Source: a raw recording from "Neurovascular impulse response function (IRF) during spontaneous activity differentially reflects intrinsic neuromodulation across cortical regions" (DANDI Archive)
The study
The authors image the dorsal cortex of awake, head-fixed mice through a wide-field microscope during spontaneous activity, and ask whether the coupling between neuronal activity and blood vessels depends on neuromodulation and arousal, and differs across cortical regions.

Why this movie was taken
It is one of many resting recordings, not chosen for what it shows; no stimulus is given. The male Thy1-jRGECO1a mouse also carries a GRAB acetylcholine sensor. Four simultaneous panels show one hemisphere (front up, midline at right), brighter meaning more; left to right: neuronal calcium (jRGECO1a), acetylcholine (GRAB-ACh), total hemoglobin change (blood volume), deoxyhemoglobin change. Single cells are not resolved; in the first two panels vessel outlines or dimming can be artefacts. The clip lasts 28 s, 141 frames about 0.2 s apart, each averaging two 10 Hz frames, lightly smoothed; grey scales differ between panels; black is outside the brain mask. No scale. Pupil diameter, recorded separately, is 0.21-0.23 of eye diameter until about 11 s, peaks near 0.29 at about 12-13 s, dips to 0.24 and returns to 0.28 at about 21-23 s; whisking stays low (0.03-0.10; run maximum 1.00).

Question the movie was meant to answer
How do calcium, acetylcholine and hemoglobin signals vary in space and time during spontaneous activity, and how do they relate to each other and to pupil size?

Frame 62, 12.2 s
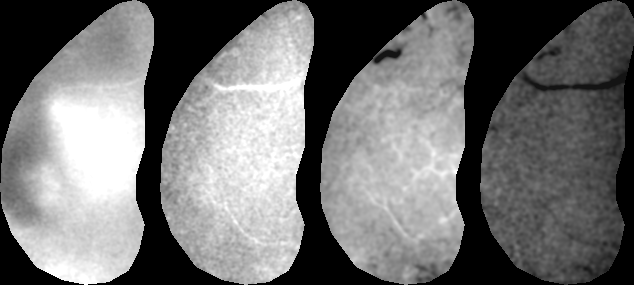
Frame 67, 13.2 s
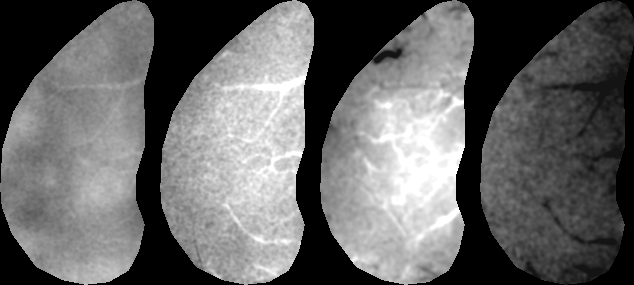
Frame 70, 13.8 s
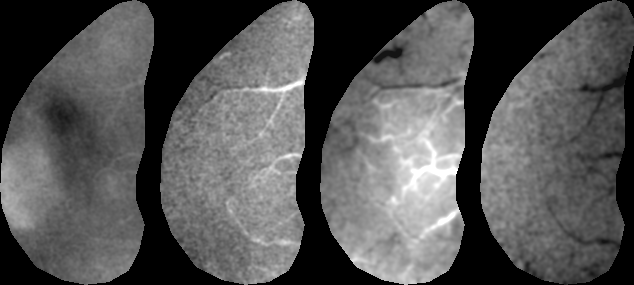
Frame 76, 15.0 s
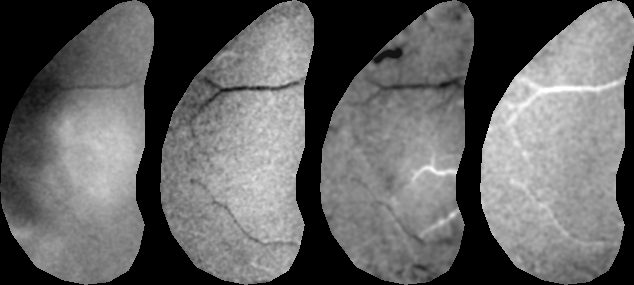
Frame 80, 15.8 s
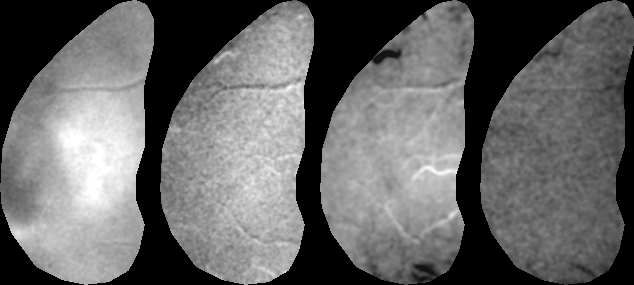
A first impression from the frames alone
Three medial bursts draw very unequal blood-volume responses: only the first, at the abrupt arousal onset, fills the vascular tree. Seen: the 12.0-12.2 s block is followed by strong filling of branching vessels and tissue at 12.8-13.2 s. The 15.8 s block is also intense and lasts roughly a second, yet medial blood volume rises only modestly. The 21.6-22.0 s block is weaker and falls on the second pupil peak with high acetylcholine, yet no surge follows. Established: hyperemia can be nonlinear, partly refractory and modulated by acetylcholine and noradrenaline. Inference: vascular gain may depend on an abrupt arousal onset or on rest since the last hyperemia, rather than on calcium or pupil level alone. The calcium display saturates at 12 s, so a simple proportional response is not excluded.

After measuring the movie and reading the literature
Bigger, longer brain bursts draw more blood
In one resting mouse, three bursts of cortical activity drew unequal blood surges; the first burst was itself larger and longer and the later two met a blood-volume drop shared across the imaged cortex, but a modest surplus for the first burst stays unexplained.

What could not be shown comes first. Whether vascular gain depends on rest or abrupt onset cannot be decided from these clips: the pooled test over 23 bursts in six movies is null (rho -0.05), but it misses an injected tripling of gain 86% of the time. Norepinephrine was not imaged.

The observation holds, in three of three bursts of one mouse. Medial HbT peaks at 3.5, 1.8 and 1.3 uM above baseline, against noise of about 0.3, and only burst 1 newly fills the branching vessels; the bright arteries in burst 2 are left over.

The bursts are themselves unequal. Integrated calcium is 13.8, 9.5 and 6.5 %.s. Per unit of calcium, burst 1 draws about 1.25-1.5 times as much as the others, also in pixels that never saturate.

Volume in frontal cortex also falls at about 17.4 and 23.4 s, and this shared change meets bursts 2 and 3. In-sample, one calcium kernel plus frontal HbT explains 92% of medial HbT, against 62% for calcium alone. In blocked cross-validation the frontal term helps in 6 of 6 movies, more than any time-shifted frontal trace. It is not an independent cause, being partly predictable from medial calcium.

Measurements against this reading: with burst 1 held out, its peak is underpredicted (2.38 against 3.20 uM); a free gain prefers 1.6 (1.3-2.1) for burst 1, and the order of gains follows rest in 3 of 3 bursts; in 968 a burst after 7.6 s rest prefers 1.6, though the largest bursts there show no advantage for the first; and calcium predicts medial-minus-frontal HbT poorly in three of six movies. So the first reader's refutation, one linear kernel predicting all three within noise, is not met. A mildly supralinear response is not excluded, and acetylcholine cannot be separated from calcium (r 0.87).

Could the excerpting produce it? Clipping lowers both calcium and HbT of burst 1 and explains only part of the surplus. Averaging two frames cannot create a surge lasting over 2 s. Wide-field projection blurs depth and leaves vessel signals in the fluorescence panels. The short excerpt limits the kernel most: three bursts, 28 s.

The source abstract already reports that a calcium-only response function fails at high arousal (the paper was not found). Pisauro 2016 (PMC4922613) described a local component plus a pupil-linked global one. The clip is best read as an illustration of this. What is left as new is the burst-1 surplus, from one episode and without a tested cause.

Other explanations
1) Gain that depends on rest or abrupt onset (first reader), about 20%. For: surplus of about 1.3-1.6 for burst 1; preferred gains of the three bursts follow rest (3 of 3); in 968 the burst after 7.6 s rest prefers 1.6. Against: in 968 the largest bursts prefer 0.9, 0.9, 1.3 and 0.9 after removal of the frontal component, with no advantage for the first, although raw HbT there gives scattered values from 0.2 to 2.9; bursts 2 and 3 differ little in peak per calcium. The pooled null is not evidence against it.

2) Calcium clipping alone, about 5%. Three frames; never-saturated pixels show a 1.3-fold surplus; adding 6% dF/F to clipped pixels raises the held-out medial-minus-frontal peak only from 1.92 to 2.23 against 2.71 observed. It contributes.

3) Static supralinearity, about 10%, not excluded. A power of 1.6 fits the peaks better (2.74/1.88/1.23 against 2.72/1.65/1.15), though overall R2 is 0.848 against 0.860.

4) Acetylcholine sets the gain. Adding ACh moves R2 from 0.62 to 0.66 here and its coefficient changes sign across movies; in 990 it helps as much as frontal HbT (0.80) but with negative sign. ACh correlates 0.87 with calcium and -0.78 with HbR, and 3-9% jRGECO1a crosstalk at 470 nm is reported, so it is not separable.

5) Motion or splicing: unlikely.

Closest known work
PMC4922613, Pisauro 2016 (opened in passages), nearest: hemodynamic activity in awake mouse visual cortex is a local stimulus-driven component plus a global component correlated with pupil. Same structure; differs in using stimuli, posterior cortex and no calcium.

Record of dandiset 001211 (opened): same data; IRF fails at high arousal. No burst-history test in the abstract.

PMC10592480 (opened in passages): calcium and HbT across awake mouse cortex, consistent with linear convolution; no gain comparison within a bout in the passages read.

PMC7713412 (opened in passages): cortical blood-volume responses shrink after early runs in rats; adaptation over minutes, not seconds.

PMC10923894 (opened in passages): responses last longer in quiet-to-running than in continuous quiet; loss of NE neurons both attenuates and augments hyperemia. Stimulus-evoked, arteriole level.

PMC11177117 (opened in passages): imaging system and crosstalk.

PMC7758068 (abstract only): large HbT changes with sleep and arousal state.

Left as new: at most the burst-1 surplus, from one episode.

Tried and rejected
Pooled rest-time test: null but failed its positive control (7-14% detection), so withdrawn as evidence. It also excludes the largest 968 bout (30.6-37.4 s) and four other bursts at clip edges. Two-gamma kernels trained only on t < 14.6 s: unstable, occipital fit runs to about -10 uM. Pattern-based recovery of clipped calcium: changed almost nothing, replaced by a sensitivity test. Trough-to-peak HbT: misleading for burst 2, which starts on the tail of burst 1. ACh as extra regressor. Power-law calcium: no better overall.

